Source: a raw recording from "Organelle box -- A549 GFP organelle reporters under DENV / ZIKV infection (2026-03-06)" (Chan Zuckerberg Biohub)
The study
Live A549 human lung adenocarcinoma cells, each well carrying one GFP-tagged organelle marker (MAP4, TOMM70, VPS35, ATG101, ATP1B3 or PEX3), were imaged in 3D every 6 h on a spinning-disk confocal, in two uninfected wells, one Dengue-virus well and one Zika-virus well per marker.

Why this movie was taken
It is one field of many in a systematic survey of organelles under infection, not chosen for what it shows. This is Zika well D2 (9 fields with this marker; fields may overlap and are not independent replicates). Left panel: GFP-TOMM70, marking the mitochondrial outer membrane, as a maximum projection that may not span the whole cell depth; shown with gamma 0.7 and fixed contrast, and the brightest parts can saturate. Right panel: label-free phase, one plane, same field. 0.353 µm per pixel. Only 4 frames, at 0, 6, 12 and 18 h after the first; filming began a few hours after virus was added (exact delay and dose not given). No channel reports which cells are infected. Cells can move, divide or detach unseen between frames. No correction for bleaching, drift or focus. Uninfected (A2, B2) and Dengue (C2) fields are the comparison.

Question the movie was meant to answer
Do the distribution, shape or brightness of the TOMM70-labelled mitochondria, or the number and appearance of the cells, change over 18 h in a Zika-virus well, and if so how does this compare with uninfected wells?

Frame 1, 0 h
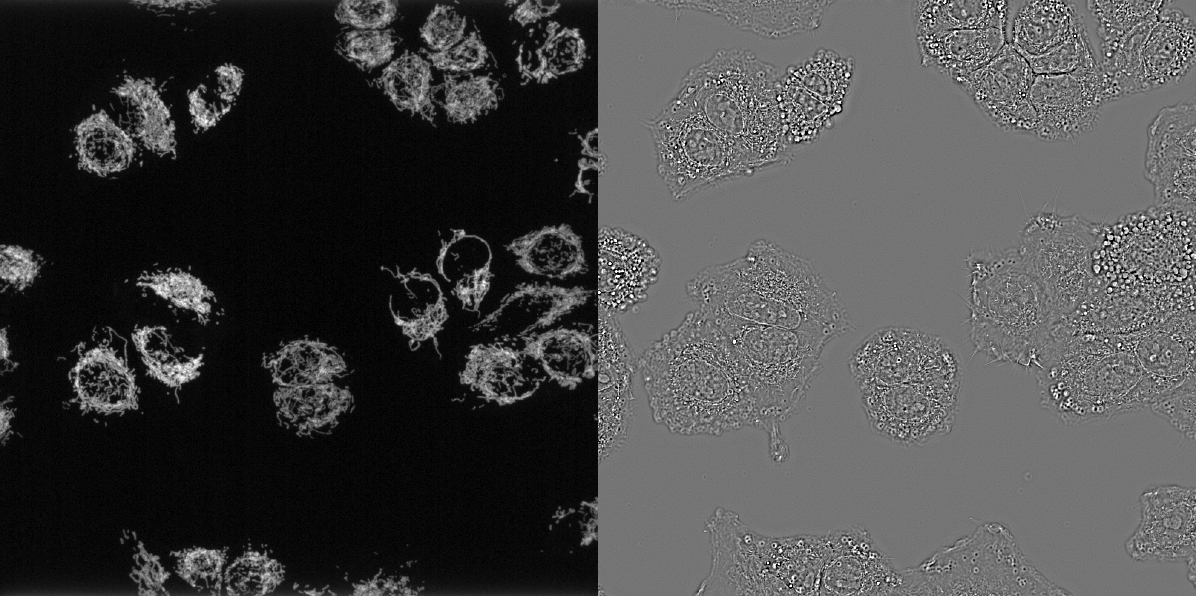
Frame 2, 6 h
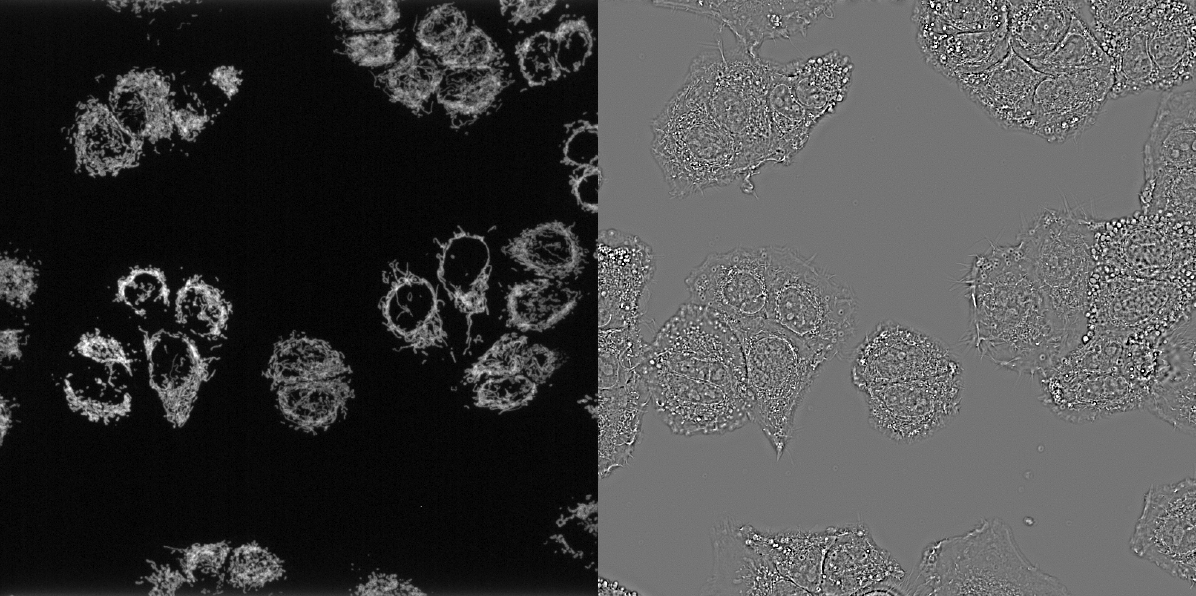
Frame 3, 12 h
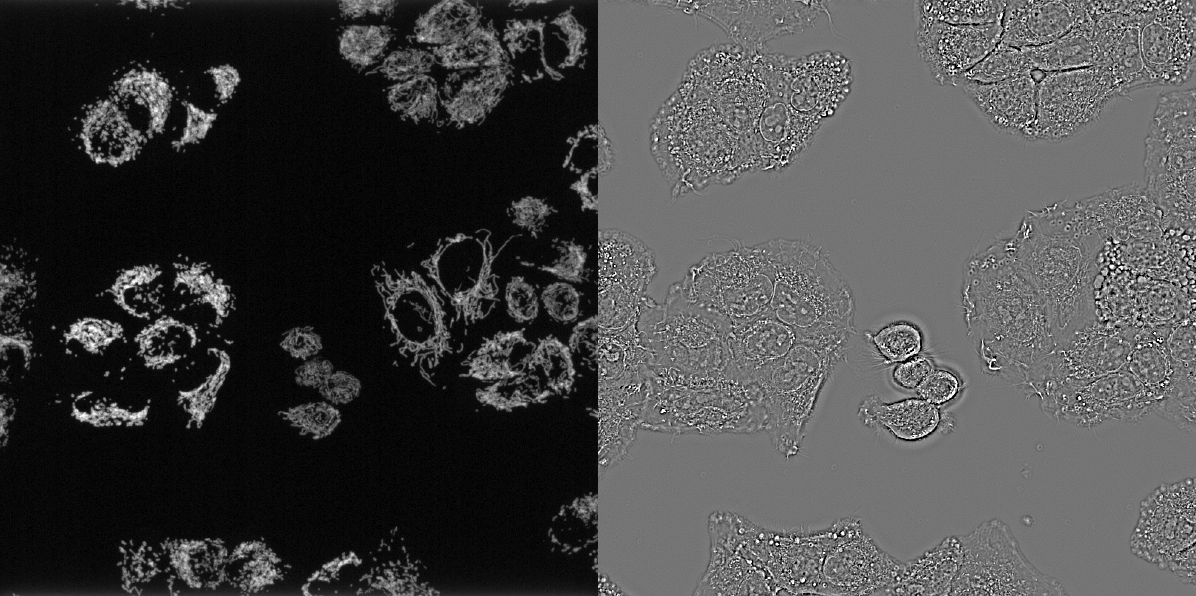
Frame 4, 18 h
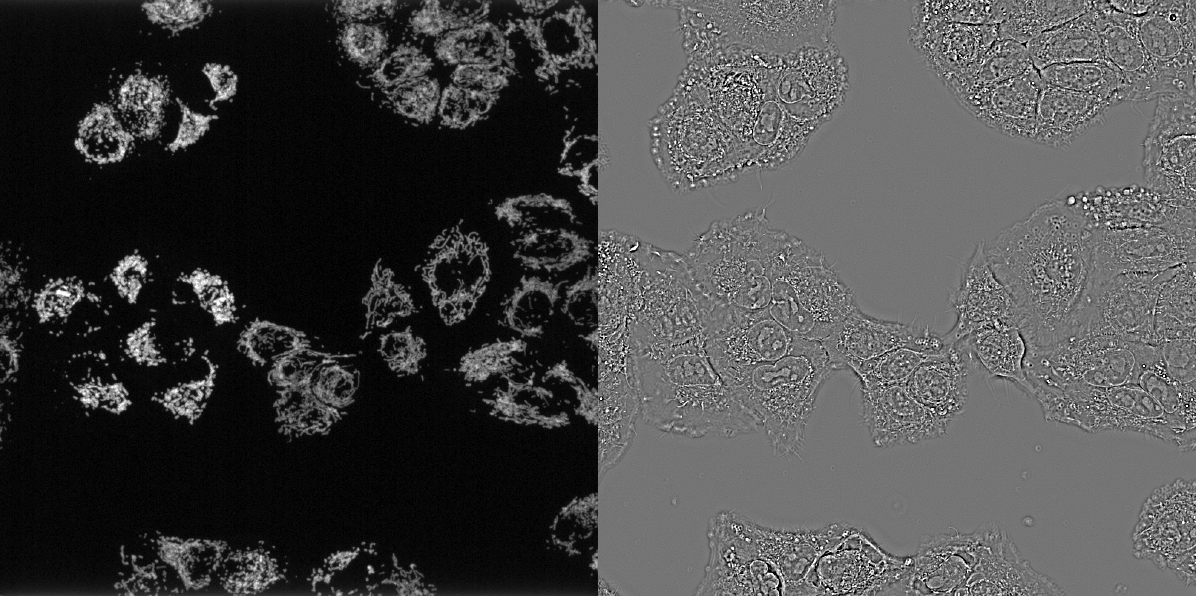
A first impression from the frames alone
Mitochondria fragment island by island, within the same 6 h window. Cells of two separated islands go from mostly tubular networks at 6 h to short rods and dots at 12 h, and the left-hand island goes further by 18 h. Cells in the centre, upper right and right-hand island keep threads in the same frames, so a field-wide focus or medium effect is unlikely. Fusion and fission are known to respond to infection, stress and cell-cycle stage, but agreement within an island suggests something shared: lineage, local virus spread or local signalling. No channel shows infection, so Zika is only one candidate.

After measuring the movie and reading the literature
Mitochondria break up in patches of Zika-well cells
In one Zika-virus-well film, thread-like mitochondria had turned into short rods and dots in 6 of 7 measured cell regions of two cell groups by 18 hours, but in only 1 of 17 regions of three other groups in the same picture; which cells were infected was not recorded, so the cause is untested.

Mitochondria usually form long threads, kept so by a balance of fusion and fission. In this Zika-well field the threads break into rods and dots in some patches of cells and not others. Which cells are infected was not recorded, so the cause is untested.

By eye, the left island has threads at 0–6 h, mostly rods at 12 h, and rods and dots at 18 h; two upper-left cells are dotted by 12 h; central, upper-right and right cells keep threads. By an anisotropy score that falls with filament length on synthetic images, 5 of 9 regions in the two islands are below the uninfected 10th percentile at 12 h and 6 of 7 at 18 h, against 0 of 15 and 1 of 17 in the three comparison groups. Blur and dimming push the score the other way. Overlap in the projection and thickening were not tested.

Parts of the reader's statement fail. Some regions are already low at 6 h; the left island steps most after 12 h; bottom cells change too; two upper-left cells do not change. Two other measures did not show the main-field fall consistently.

Fragmentation appears in 3 of 3 Zika fields opened, all from one well: about 48 of 117 regions are low at 18 h, against 4 of 76 uninfected and 9 of 43 Dengue. Medians match at 0, 6 and 12 h and differ at 18 h. Main's own 18 h median is close to one control. Patchiness is strong in main and ZIKV_8, absent in ZIKV_7, and weaker but present in some Dengue and uninfected frames, so it is not a Zika signature.

The best explanation, inferred, is infection of some cells, with neighbours agreeing through ancestry or local virus. Zika fragments mitochondria in retinal, neural and trophoblast cells. In A549 its replication sites gather on one side of the nucleus, and mitochondria condense onto the same kind of site with West Nile virus. One-sided mitochondria in the left island fit, but uninfected cells can look similar. A well effect stays open, and so does lineage: brighter regions score lower in uninfected fields too.

The record has no paper. The nearest paper is PMC7381349, which scored tubular against fragmented mitochondria in fixed Zika-infected retinal cells. What is left as new is a live series in A549 cells and neighbour agreement in two of three fields. Viral staining of the same cells at the end would settle the cause.

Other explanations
(1) Lineage or pre-existing state. For: left and upper-left cells are brighter at 0 h; brighter regions score lower at 18 h, clearly in both uninfected fields (rho -0.52, -0.60) and less so in Zika fields (-0.25 to -0.45), not in Dengue (-0.05); neighbours resemble each other in some uninfected and Dengue frames and in main at 0 h. Against: the island difference grew after 0 h; low regions are rare in uninfected fields at 18 h. About 35% as the reason neighbours agree, about 10% as the cause of fragmentation.
(2) Bystander signalling: cannot be separated from infection here; about 10%.
(3) Well D2 effect, confluence, light or GFP-TOMM70 load. For: one well only. Against: same filming in control wells with little change. About 15%.
(4) Crowding, thickening or projection overlap rather than true breakage: untested; separate dots seen at edges; about 10% as the main reason for the score change.
(5) Cell cycle: the centre cells divide and are threaded afterwards; left-island cells do not round up in sampled frames; under 5%.
(6) Focus, bleaching, saturation: tests go the wrong way; under 3%.

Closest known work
Nearest overall: PMC7381349 (opened at passages): more fragmented mitochondria at 48 h in two Zika-infected retinal epithelial lines, scored tubular v fragmented; notes that Huh-7 cells show elongation instead. Fixed cells.
PMC13288479 (opened at passages): same A549 line; Zika replication vesicles cluster on one side of the nucleus in about 80% of infected cells at 24 h; mitochondria condense onto that cluster by 30 h, shown with West Nile virus. Fixed; passages read do not describe fragmentation.
PMC7785723 (opened at passages): Zika fragments mitochondria into short rods and puncta at 24 h in neural stem and SNB-19 cells, scaling with viral protein; fixed.
PMC10539660 (opened at passages): fragmentation from 4 h in JEG-3 cells; elongation in cord stem cells.
PMC4696832 (opened at passages): Dengue impairs mitochondrial fusion in A549 by cutting mitofusins.
PMC10754076 (opened at passages): live Zika replication compartments; no mitochondrial result found.
PMC9640912, PMC5850402: not opened.
Left as new: a live 18 h series in A549 cells and agreement of neighbours in two of three Zika fields. Neither is tied to infection here.

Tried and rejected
Component skeleton length and short-fragment fraction: went against the reading (ZIKV_8 short fraction 0.140 to 0.107; main 0.190 to 0.177); I judged them dominated by merging of crowded mitochondria, since cells visibly dotted did not score short. Line-opening ratio: noisy per island, rises in upper-left after 6 h; its low tail agrees at 18 h (0.32, 0.45, 0.48 Zika v 0.08, 0.17 uninfected) but Dengue was 0.37. Anisotropy was kept because it agreed with what I saw and with synthetic filaments, so the choice of measure was made after looking. Indented nuclei and one-sided mitochondria as infection markers: rejected, seen in uninfected fields. Searches for focus- or island-level mitochondrial agreement found nothing relevant.

